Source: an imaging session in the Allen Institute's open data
# Two motor cortex neurons take turns earning water, and one steps up its bursts late

A mouse was given control of a water spout through a single neuron in its motor cortex. With the first neuron it mostly failed. That cell tended to fire while the mouse drank, when firing could no longer earn anything. Control then passed to a second neuron in the same patch of cortex, one that already fired while the mouse waited for the spout. After a quiet first 16 minutes, this cell produced large bursts four times as often, and about three times its average before it had control.

It also became more responsive to the moving spout, and in a few long pauses after reward its bursts coincided with brief, probing licks. The increase may be learning, but a change in the mouse's state could also explain it. All measurements below come from one session in one mouse.

## The circuit and the task

Layer 2/3 of motor cortex combines sensory input with activity related to the animal's own movements. Ordinarily nobody knows what one of its neurons contributes to an action. A brain-computer interface settles the matter by making one chosen cell's signal the only route to reward. In a study of this task in other mice, the chosen neuron typically became more active within about 40 trials while most of its neighbours changed little, and local connections changed too (Daie and colleagues, bioRxiv preprint, 2026).

Here a seven-month-old female mouse sat with her head fixed under a two-photon microscope. Twenty-one hand-picked cells were followed 125 micrometres deep in primary motor cortex, near the top of layer 2/3. Their cell types are unknown. Their fluorescence reports calcium, and so indirectly spikes. An "event" below is a brief rise clearly above the noise, and a "large burst" is an event more than 300% above the cell's baseline brightness.

Each trial began with the spout withdrawing and a cue sounding. Whenever the controlling cell's brightness exceeded a threshold, the spout stepped closer, about 0.4 seconds later. If it covered 6 millimetres, eleven or twelve steps, within ten seconds, the next lick released water. After a reward, the next trial was held back until the cell fell quiet.

The session began with five minutes of rest. The first neuron, cell A, then had control for 66 trials, and the second, cell B, for 157.

## The first improvement did not come from the neuron

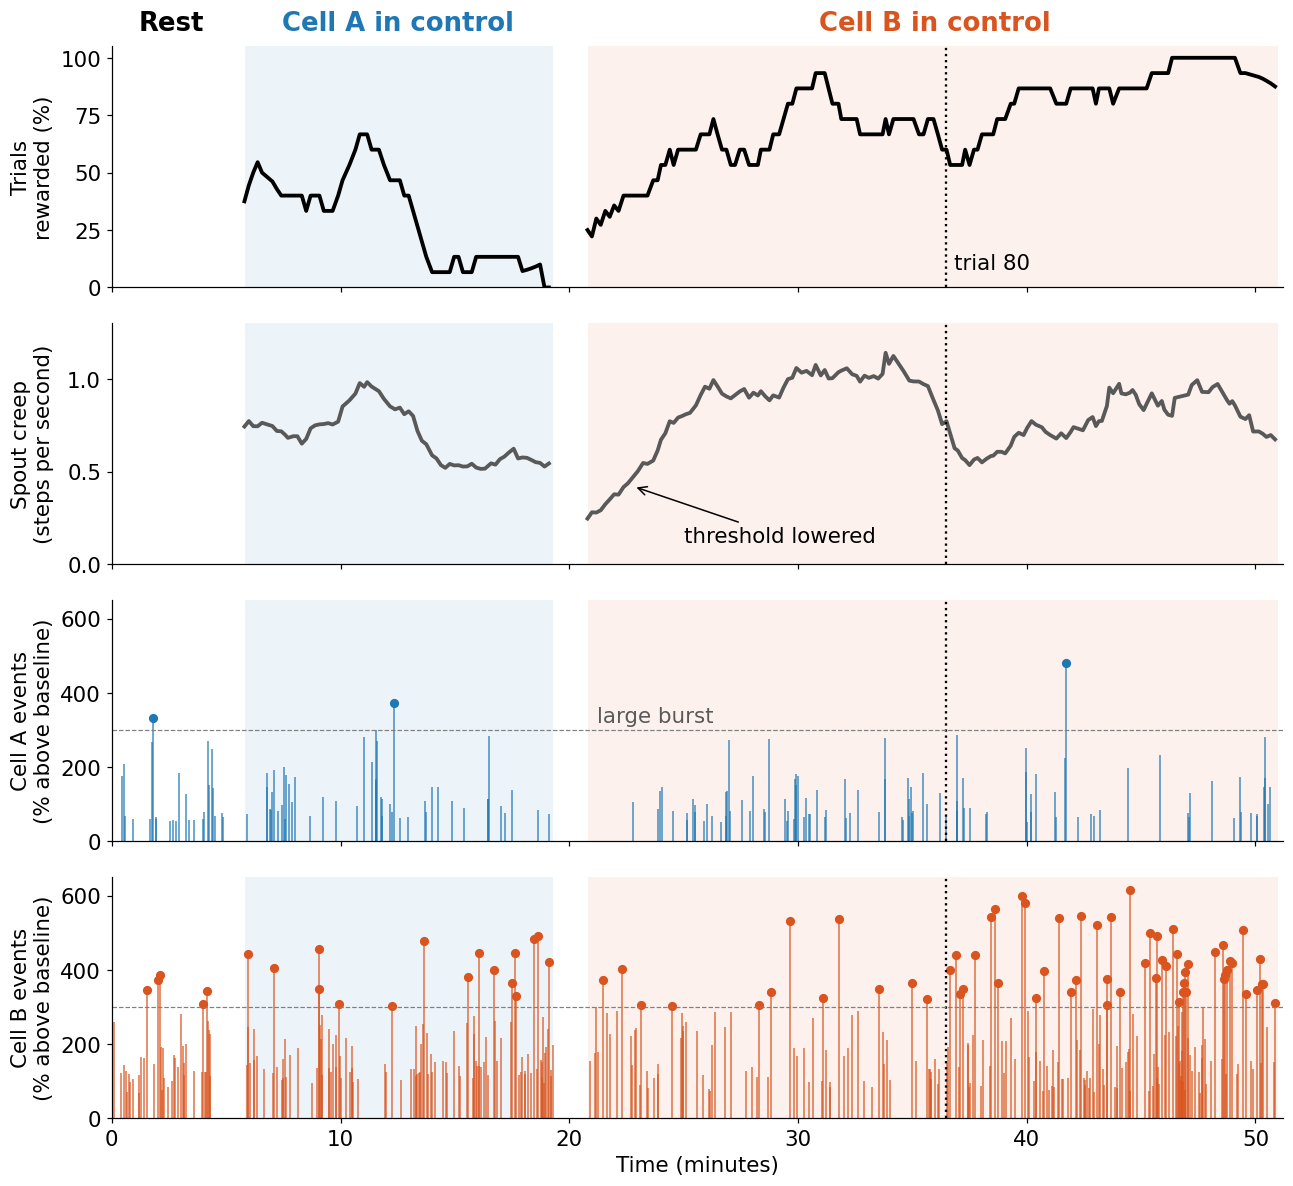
The figure follows the whole session: success at the top, then the spout's background movement, then every event in the two cells, with dots marking large bursts.

The spout moved even when its controlling cell showed no event. Single images were noisy enough to cross the threshold, and about four in five crossings lasted just one image. The result was a steady creep, which mattered because one step per second is nearly enough to win a trial.

Under cell A, 73% of steps were creep, and 6 of the 19 rewards came with no clear event in the cell, though faint spikes could have been missed. Cell A never increased its firing. Its event rate while the mouse waited went from 2.8 per minute in the first half of its block to 2.0 in the second. Meanwhile its baseline dimmed by 6%, and creep slowed from 0.82 to 0.56 steps per second. Success collapsed from 16 of 33 trials to 3 of 33.

Under cell B, success climbed from 35% in the first 20 trials to 75% in trials 41 to 80. That looks like the usual rapid learning, yet cell B fired no more than before: 5.3 events per minute at first and 4.4 later, with about one large burst per minute in both periods. What changed was the apparatus. The experimenter lowered the threshold around trial 11, and the computer went from handling 16 images per second to 24. Creep more than doubled, from 0.45 to 1.01 steps per second. The mouse was winning more often without extra help from the neuron.

## Cell B changed after about 80 trials

Before trial 80, cell B produced 12 large bursts, or 0.8 per minute. After it, the cell produced 50, or 3.4 per minute. Shuffling the order of trials almost never produced so large a change, although a gradual climb fits as well as a sudden switch. The late rate also exceeded the cell's rate at rest (1.0 per minute) and while cell A had control (1.2).

Large bursts were decisive. One typically moved the spout ten steps, against three for a small event, and 38 of the 43 that fell in the waiting period completed the trial within 1.5 seconds. Bursts also came earlier. Events above 200% tripled in the first three seconds after the cue, from 3.0 to 9.1 per minute, and rose only from 2.8 to 4.3 later in the wait. In the last 40 trials the mouse won 37, and the spout arrived in a median of 3.9 seconds, compared with 6.2 seconds before the change.

The rest of the sample did not follow. Cell B's average fluorescence rose by 15% of baseline, while no other cell gained more than 4%. Its event rate doubled, whereas the median neighbour's fell by 13%. That argues against a general rise in arousal. A better view of the cell is also an unlikely explanation, since its baseline brightness barely moved.

But activity also shifted without conditioning. Cell B's event rate had halved when it took control, so the doubling largely restored its earlier level. In the last 20 trials under cell A, when its firing earned nothing, it had already reached 2.3 large bursts per minute, not clearly below its late rate. Over those same trials, a neighbour that never had control raised its average fluorescence by 57%.

The image also briefly jolted by about 6 micrometres in depth on trial 79, perhaps because the mouse shifted posture. Creep then slowed to 0.64 steps per second over the next 37 trials. One guess is that the mouse had little reason to change while noise did most of the work, and that reward began to favour large bursts once creep weakened. A new posture that happened to engage the cell would fit equally well.

## The two cells belonged to opposite phases of the trial

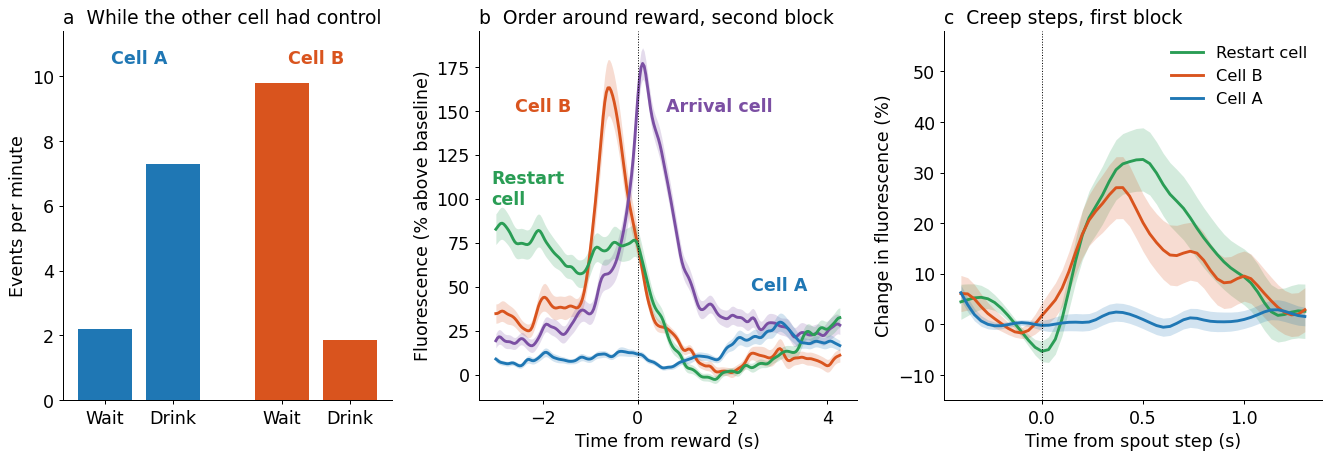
Each cell can be judged fairly during the block in which the other had control, when its own firing had no consequences (panel a). Cell A produced 2.2 events per minute while the mouse waited and 7.3 while it drank. Cell B did the reverse, with 9.8 while waiting and 1.9 while drinking. Both biases exceeded chance, although cell B's drinking rate rests on only 19 rewards.

Their neighbours divided along the same line. Twelve of the 21 cells had a clear preference in the second block, seven for waiting and five for drinking. All twelve kept it in both halves of that block, and eleven had leaned the same way in the first block. Across all 21 cells, the strength and direction of the preference correlated at 0.89 between halves. The change in cell B left this division in place.

Around each reward the cells followed a consistent order (panel b; shading in all figures is the standard error). Cell B peaked 0.6 seconds before the water, as the task required. An "arrival cell" peaked 0.1 seconds after it. A "restart cell", described below, was active through the wait and fell silent during drinking. Cell A peaked three seconds after the reward, as licking tailed off. The order was the same for early and late rewards.

The probable mechanism is that waiting and drinking are different motor states which recruit different groups of cells. This may explain cell A's failure. Its favoured occasion for firing came only after a success, too late to earn anything. But two cells cannot establish a rule. Cell A was also less active overall, and it lost control after 66 trials, sooner than cell B took to change.

## The moving spout excited cell B before cell B controlled it

Creep provides a natural experiment, because it delivers steps at moments the mouse does not choose. During the first block, 192 isolated creep steps arose from noise in cell A's signal. Cell B produced an event within 0.7 seconds after 16% of them, compared with 8% at other moments in the same trials (panel c). The restart cell responded after 18%, compared with 7%. Cell A showed little response.

Each step also shook the image slightly, but vibration does not readily explain discrete calcium events. The responses remained when the tongue did not touch the spout. Their likely source is the sound or feel of the step, or a small movement that it provoked. In the published version of the task, a pole on the spout gives the whiskers this kind of feedback.

Handing control to cell B could therefore close a loop, with the cell moving the spout and the spout exciting the cell. Yet in its first 80 trials the response all but vanished: events followed 8% of creep steps, against 7% of other moments. Afterwards they followed 30%, against 14%. The restart cell's average rise after a step grew too, from 24% to 63% of baseline. The mouse may have become more attentive to the spout, or moved more in answer to it.

## In a few long pauses, bursts came with a probing lick

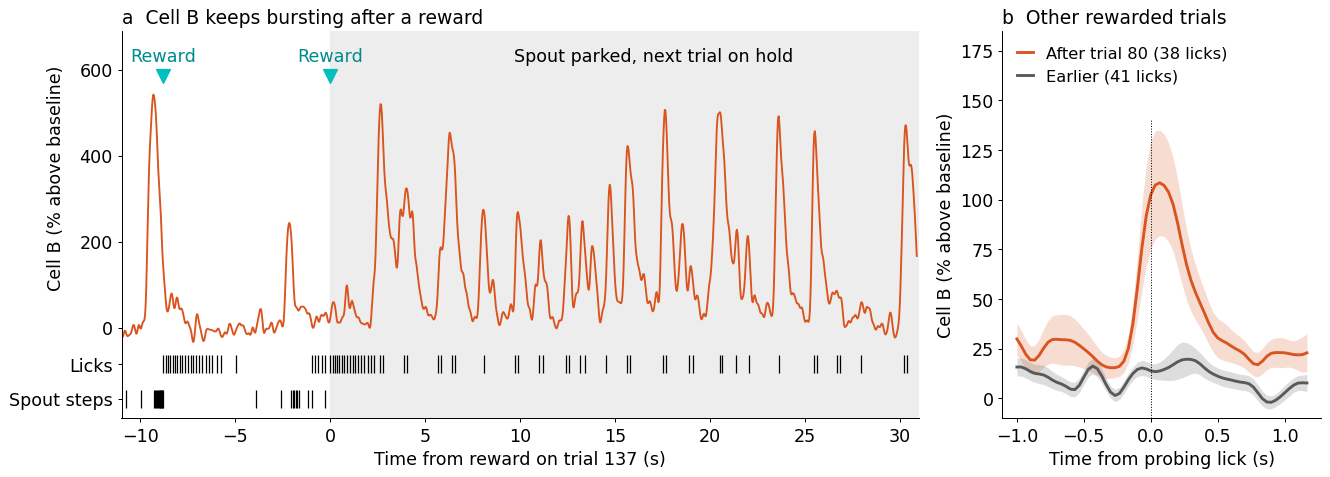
Before trial 80, all 12 of cell B's large bursts fell in the waiting period. Afterwards, 19 of 50 fell outside it, where they earned nothing and could delay the next trial. About half of these came on trial 137 (panel a). After the reward, cell B fired 16 events and held up the task for 31 seconds, against a usual pause of between four and five. The spout did not step once, so the bursts did not need its movement. This episode does not account for the overall increase: without the three longest trials, the late rate is still 3.0 large bursts per minute.

These pauses are revealing because the spout was parked within reach, where licks could be registered. On trial 137 the mouse stopped drinking and began to make single or double licks. Call a lick that follows at least half a second without licking a probing lick. Of the 16 events, 14 fell within 0.3 seconds of one, where chance would give six or seven. The link recurred after other late rewards, for 10 of 25 events against about four expected.

Before the change, cell B fired with 2 of 41 probing licks made after a reward. Afterwards it fired with 10 of 38, leaving out trial 137 (panel b). But those ten came from just six trials, all among the last 40, in pauses that the cell's own activity prolonged. Its signal began to rise at about the moment of tongue contact or slightly before. Yet it stayed nearly silent through the rhythmic licking of drinking, which makes a simple artefact of tongue movement unlikely.

Cell B may take part in launching an exploratory movement of the tongue or jaw. That the mouse used this movement to earn water is only a guess. The link appeared well after bursts began to increase, and in late waiting periods only 13 of 105 probing licks came with an event, about the chance level. Most bursts in the wait began with the spout too far away to register licks, however, and video of the face was not available.

## One cell marked the restart, mainly after a success

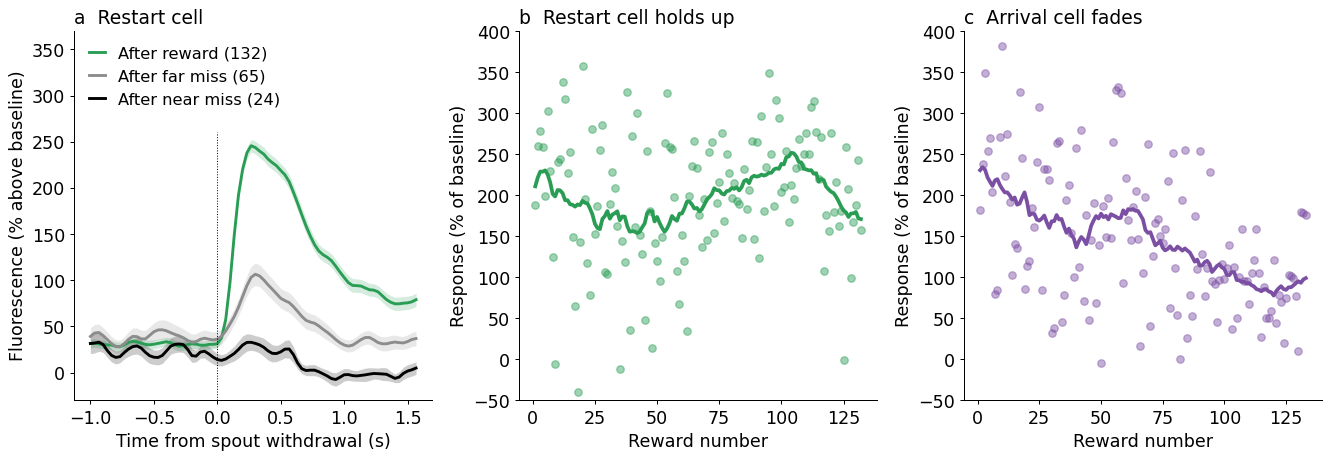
The restart cell gave a strikingly dependable response. About a tenth of a second after the spout began to withdraw, its fluorescence shot up, peaking at about a quarter of a second. But the response depended on the trial just ended (panel a). It exceeded 100% of baseline on 119 of 132 restarts after a reward, and on only 19 of 89 after a miss. The average rises were 197% and 39%.

The cue was the same in both cases. The length of the withdrawal does not explain the difference in any simple way either. After near misses, when the spout had made at least nine steps and had almost as far to go back, the cell responded just once in 24 trials. Nor had the cell merely recovered during the quiet of drinking. When it had been quiet for the preceding three seconds, the responses were still 213% after rewards and 32% after misses. The contrast also held when the mouse had been licking shortly before the restart in both cases.

The response need not be a memory of reward. After a success the spout sat at its closest and had been still for over four seconds, against typically two after a miss, and both differences seem to matter. The response was larger when the spout had overshot by an extra step or more (226% against 155%). After misses, it was larger when the spout had been still for at least three seconds (75% against 25%). The likeliest account is a sensory response to the departing spout that depends on where the spout sits, how long it has rested and how the mouse holds its face after drinking.

## The response to arrival needed no water, and it faded

The arrival cell began to rise as the spout closed in and peaked just after the water came. But it also exceeded 200% of baseline on 9 of the 10 misses in which the spout made at least ten steps, when no water came at all. It hardly responded at the start of unrewarded licking bouts. It therefore probably signals a spout very close to the face, or a movement that this provokes.

The restart response was as strong at the end of the session as at the start, averaging 196% over the first 30 rewards and 208% over the last 30 (panel b). The arrival response halved, from 199% to 92% (panel c), while its peak kept its timing. The mouse licked just as vigorously, making 7.3 licks in the first second of early rewards and 7.5 in late ones. The cell may have habituated to a repeated touch. However, its baseline dimmed by 27% in step with the decline, so a cell slipping out of view cannot be excluded.

## Cell B was already active at rest, but in different company

With no trials running, cell B produced 6.8 events per minute above 100% of baseline, almost the same as its 6.7 across the task. Five of its resting events were large bursts. The task therefore drew on a kind of firing the cell already had. In contrast, the restart cell went from about two such events per minute at rest to 13 in the task, and the arrival cell from about one to six.

During the task, the restart cell rose together with cell B's events above 200% even when the spout had not moved in the preceding second. It rose by 92% of baseline in the first block (14 events) and by 49% in the second (39 events). At rest it rose by only 9%, no more than chance, although there were just 11 events to judge from. Another cell, one that was almost continuously active, rose by 14 to 20% with these events in all three periods.

The two partners suggest that cell B receives at least two kinds of shared input, one present even at rest and one that appears when the mouse is engaged with the spout. Coactivity cannot show whether the cells are connected. It does show that cell B's partnership with the restart cell came before its conditioning.

## What the session can and cannot say

The brain moved about 3 micrometres in depth around each reward, enough to change the apparent brightness of quiet cells by 20 to 30%, and light from surrounding tissue was not subtracted. The conclusions therefore rest mostly on sharp events and on responses several times that size. Timing relative to behaviour is good to about a tenth of a second. The 21 cells were chosen by hand, so their proportions do not describe motor cortex as a whole.

Within those limits, the session shows a stable division between waiting cells and drinking cells, and one waiting cell that came to burst more often and earlier while it was being rewarded. Whether its own synapses changed, the mouse found a movement that already drove it, or the mouse's state simply shifted is left open.

